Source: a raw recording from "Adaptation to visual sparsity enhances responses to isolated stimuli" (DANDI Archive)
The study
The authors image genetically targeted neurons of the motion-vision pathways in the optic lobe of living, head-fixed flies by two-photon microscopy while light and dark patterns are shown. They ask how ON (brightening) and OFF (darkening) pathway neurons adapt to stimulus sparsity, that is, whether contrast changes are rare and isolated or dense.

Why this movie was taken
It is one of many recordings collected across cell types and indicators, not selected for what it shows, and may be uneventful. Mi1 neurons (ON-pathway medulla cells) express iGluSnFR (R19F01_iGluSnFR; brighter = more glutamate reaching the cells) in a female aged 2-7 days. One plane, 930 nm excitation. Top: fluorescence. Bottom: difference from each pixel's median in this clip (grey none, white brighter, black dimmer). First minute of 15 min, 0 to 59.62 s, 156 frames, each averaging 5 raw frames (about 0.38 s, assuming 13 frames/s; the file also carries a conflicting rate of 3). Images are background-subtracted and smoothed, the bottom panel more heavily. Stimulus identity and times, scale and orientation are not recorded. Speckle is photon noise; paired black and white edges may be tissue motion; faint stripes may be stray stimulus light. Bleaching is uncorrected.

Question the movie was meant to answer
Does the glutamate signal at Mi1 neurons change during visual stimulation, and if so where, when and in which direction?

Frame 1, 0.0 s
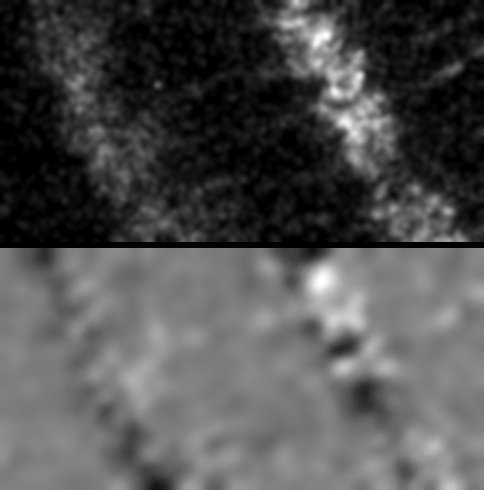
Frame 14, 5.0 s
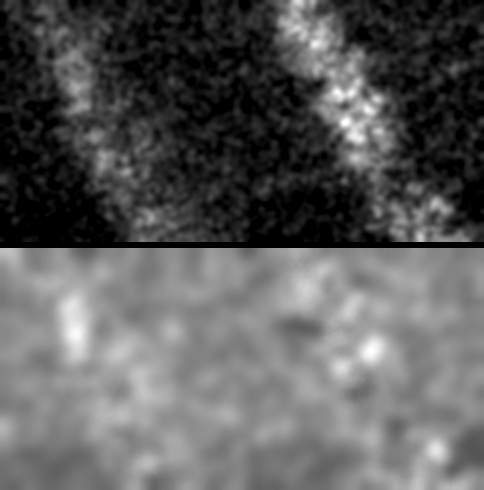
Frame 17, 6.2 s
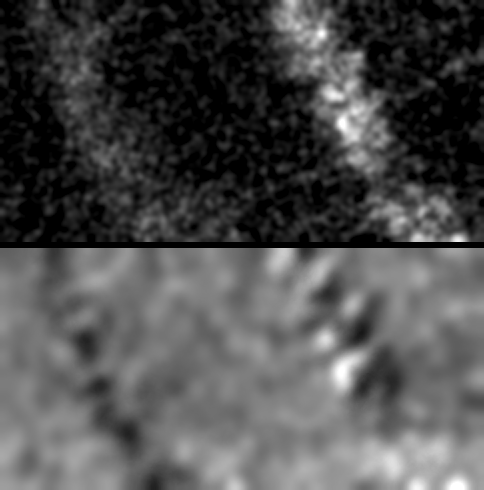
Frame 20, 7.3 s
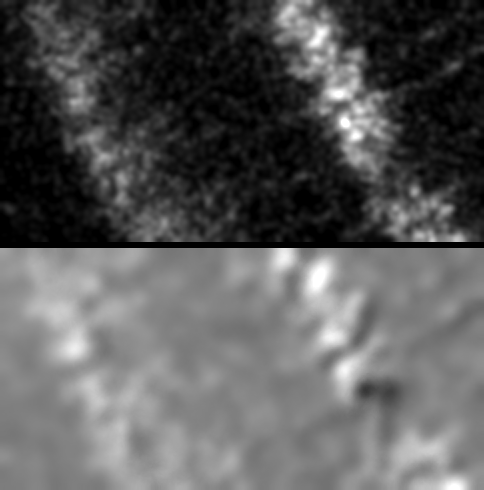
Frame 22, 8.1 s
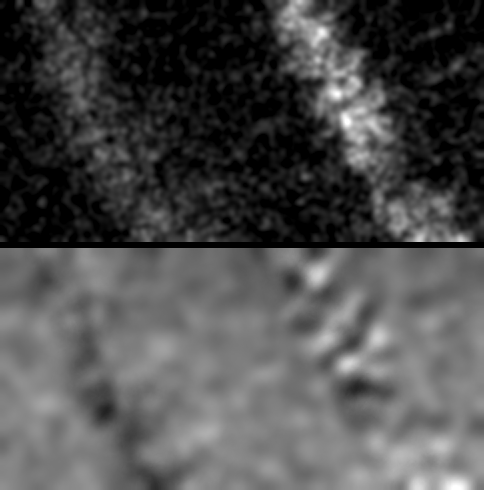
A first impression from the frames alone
Neurites continue past the brighter layer, which argues against it being M9/10 and makes its weak glutamate signal harder to explain. Seen: thin oblique processes run on beyond the brighter layer (clear at 0.0, 18.5, 33.8, 52.7, 57.7 s). Fainter ones with a similar slant cross between the layers. None is visible beyond the dimmer layer, although little tissue is in view there. Known: Mi1 ends in M9-10, so its neurites should not continue proximally past that layer. L1 arborises in M1 and M5. Inference: if these are Mi1 neurites, the brighter layer is M5 or M1, not the M9/10 suggested in the summary. Then either one L1-recipient layer shows strong OFF glutamate while the other shows little, or the dimmer layer is M9/10 and carries an unexpectedly strong OFF signal. Sensor saturation or labelled non-Mi1 processes could also explain it.

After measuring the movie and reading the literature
Fibres flank the brighter layer; identity still unproven
In five of five flies thin nerve fibres lie on both sides of the brighter of two Mi1 layers, so it is probably a middle stop along the cell, but no single fibre could be followed through it, and in four of the five its glutamate signal during a light-dark cycle is much weaker than the dimmer layer's.

Mi1 is an ON-pathway cell with arbors in three medulla layers: M1 and M5, where L1 supplies glutamate, and M9/10, its output. Two layers are in view, one bright and one dim. The first reader saw neurites running past the bright layer and argued that it cannot be the last.

What failed comes first. I could not show that any fibre passes through the bright layer: positions on its two sides do not line up better than by chance in any of five movies. No counterstain exists, stimulus times are not recorded, and the source paper could not be opened.

What is seen: fibres lie on both sides of the bright layer in five of five flies. They are in single frames and in held-out frames, so averaging did not create them. A few faint oblique lines do lie outside the dim layer, against the first reader's wording. Fibres in the column direction are absent there in all four flies with enough area, where fibres added at a quarter of normal contrast would be detected. No third band lies between the layers in any fly. The simplest anatomy makes the bright layer M5, at about 0.65; this is inference.

The dim layer rises soon after presumed darkening in five of five flies, by 0.09 to 0.28 dF/F once gap background is removed; the bright layer changes by 0.003 to 0.088. The imbalance is at least fivefold in four of five. In rec_16123765 it is less than twofold and reverses in raw units. Stray light is comparable with the bright signal in two movies, but removing it does not abolish the difference; display clipping is excluded. Five-frame averaging, about five samples per cycle, blunts fast ON-plus-OFF responses in both layers. One focal plane and the first minute only are sampled.

The nearest paper opened, PMC6845231, finds OFF-increase glutamate on Mi1 in both M1 and M5, and weak signals to ON and OFF in M9/10. So a weak M5 would be unexpected. A dim M1 would be ordinary; a dim M9/10 with strong OFF glutamate would not, although Mi9, glutamatergic and OFF-responding, is a possible source. Curvature favours M1, fibre convergence and missing primary neurites favour M9/10. If the bright layer is instead M9/10 and the fibres beyond it belong to other cells, the physiology would match print; I give that 0.2. The fibres between layers, but hardly those beyond, carry the cycle, which may be scatter or may favour this rival.

The first reader's 'not M9/10' is therefore probable, not proven, and the cause of the weak signal is untested. A z-stack with a neuropil stain would settle the layers.

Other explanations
(1) Bright = M9/10, beyond-layer fibres from other cells in the R19F01 line (about 0.2). For: physiology then matches print, strong OFF in a dendritic layer and weak ON+OFF in M9/10; in main the bright second harmonic (2.0 raw) exceeds its off-frequency maximum (1.05), though the dim layer's does as well (3.1 vs 1.55); published work used a split line, this record lists only R19F01; fibre continuity unshown. Against: an M5 band is missing between the layers in 5/5 if dim = M1, and columnar fibres are missing outside the dim layer in 4/4 if dim = M5; bright layer is in OFF phase in 4/5, with second harmonic clear only in main and marginal in 796.
(2) Bright = M1, dim = M5, fibres beyond = primary neurites (about 0.05): nothing columnar continues past the dim layer toward M9/10.
(3) Oblique plane through different columns, or another arrangement (about 0.1): not excluded.
Weak signal: display clipping excluded. Motion or bleaching would not give a difference locked to the cycle. Stray light is NOT negligible: it changes by 0.8-2.0 raw units, comparable with the bright signal in main and 889; subtracting it leaves the layer difference unchanged. Brightness alone is disfavoured by the matched pixels in 4 of 5, but these lie at the layer edge. Biochemical saturation by high resting glutamate is untested.

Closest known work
Nearest: PMC6845231 (opened, Results and caption passages). Same: Mi1 iGluSnFR with layer-by-layer OFF-increase glutamate. It reports OFF increase and ON decrease in M1 and M5, and weak increases to both in M9/10; the caption says Figure 1C plots this. Differs: iGluSnFR A184A, split driver, 5 s flashes. What is left as new: only a strong imbalance between two Mi1 layers (4 of 5 flies) whose identity is unproven.
PMC5435463 (opened, passages): Mi9 is glutamatergic, feeds T4 in M10 and is cited as OFF-responding. No glutamate imaging.
PMC6079023 (opened, passages): Mi1's largest grouped arbor is in M8-10; calcium, ex vivo. This fits neither reading decisively.
PMC10250197 and PMC12904790: opened, no match for Drosophila.

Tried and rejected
Fibre register across the bright layer: no alignment, no positive control. Layer curvature and fibre convergence point opposite ways. Retinotopic mapping between layers: correlations at most 0.50, no clean diagonal. Automatic masks missed most of the bright layer in 944 and were replaced by hand-placed lines. Fine-structure correlation outside the dim layer was contaminated by that layer's edge and replaced by the oriented-fibre test. Correction: gap-fibre regions do carry a cycle-locked signal above the off-frequency maximum in 4 of 5 (0.11-0.24 dF/F, not 765), whereas beyond-layer fibres do so only marginally in 765. Scatter from the dim layer could do this, so no claim is built on it; it does, however, leave open that the two sets of fibres differ, which would favour rival 1.

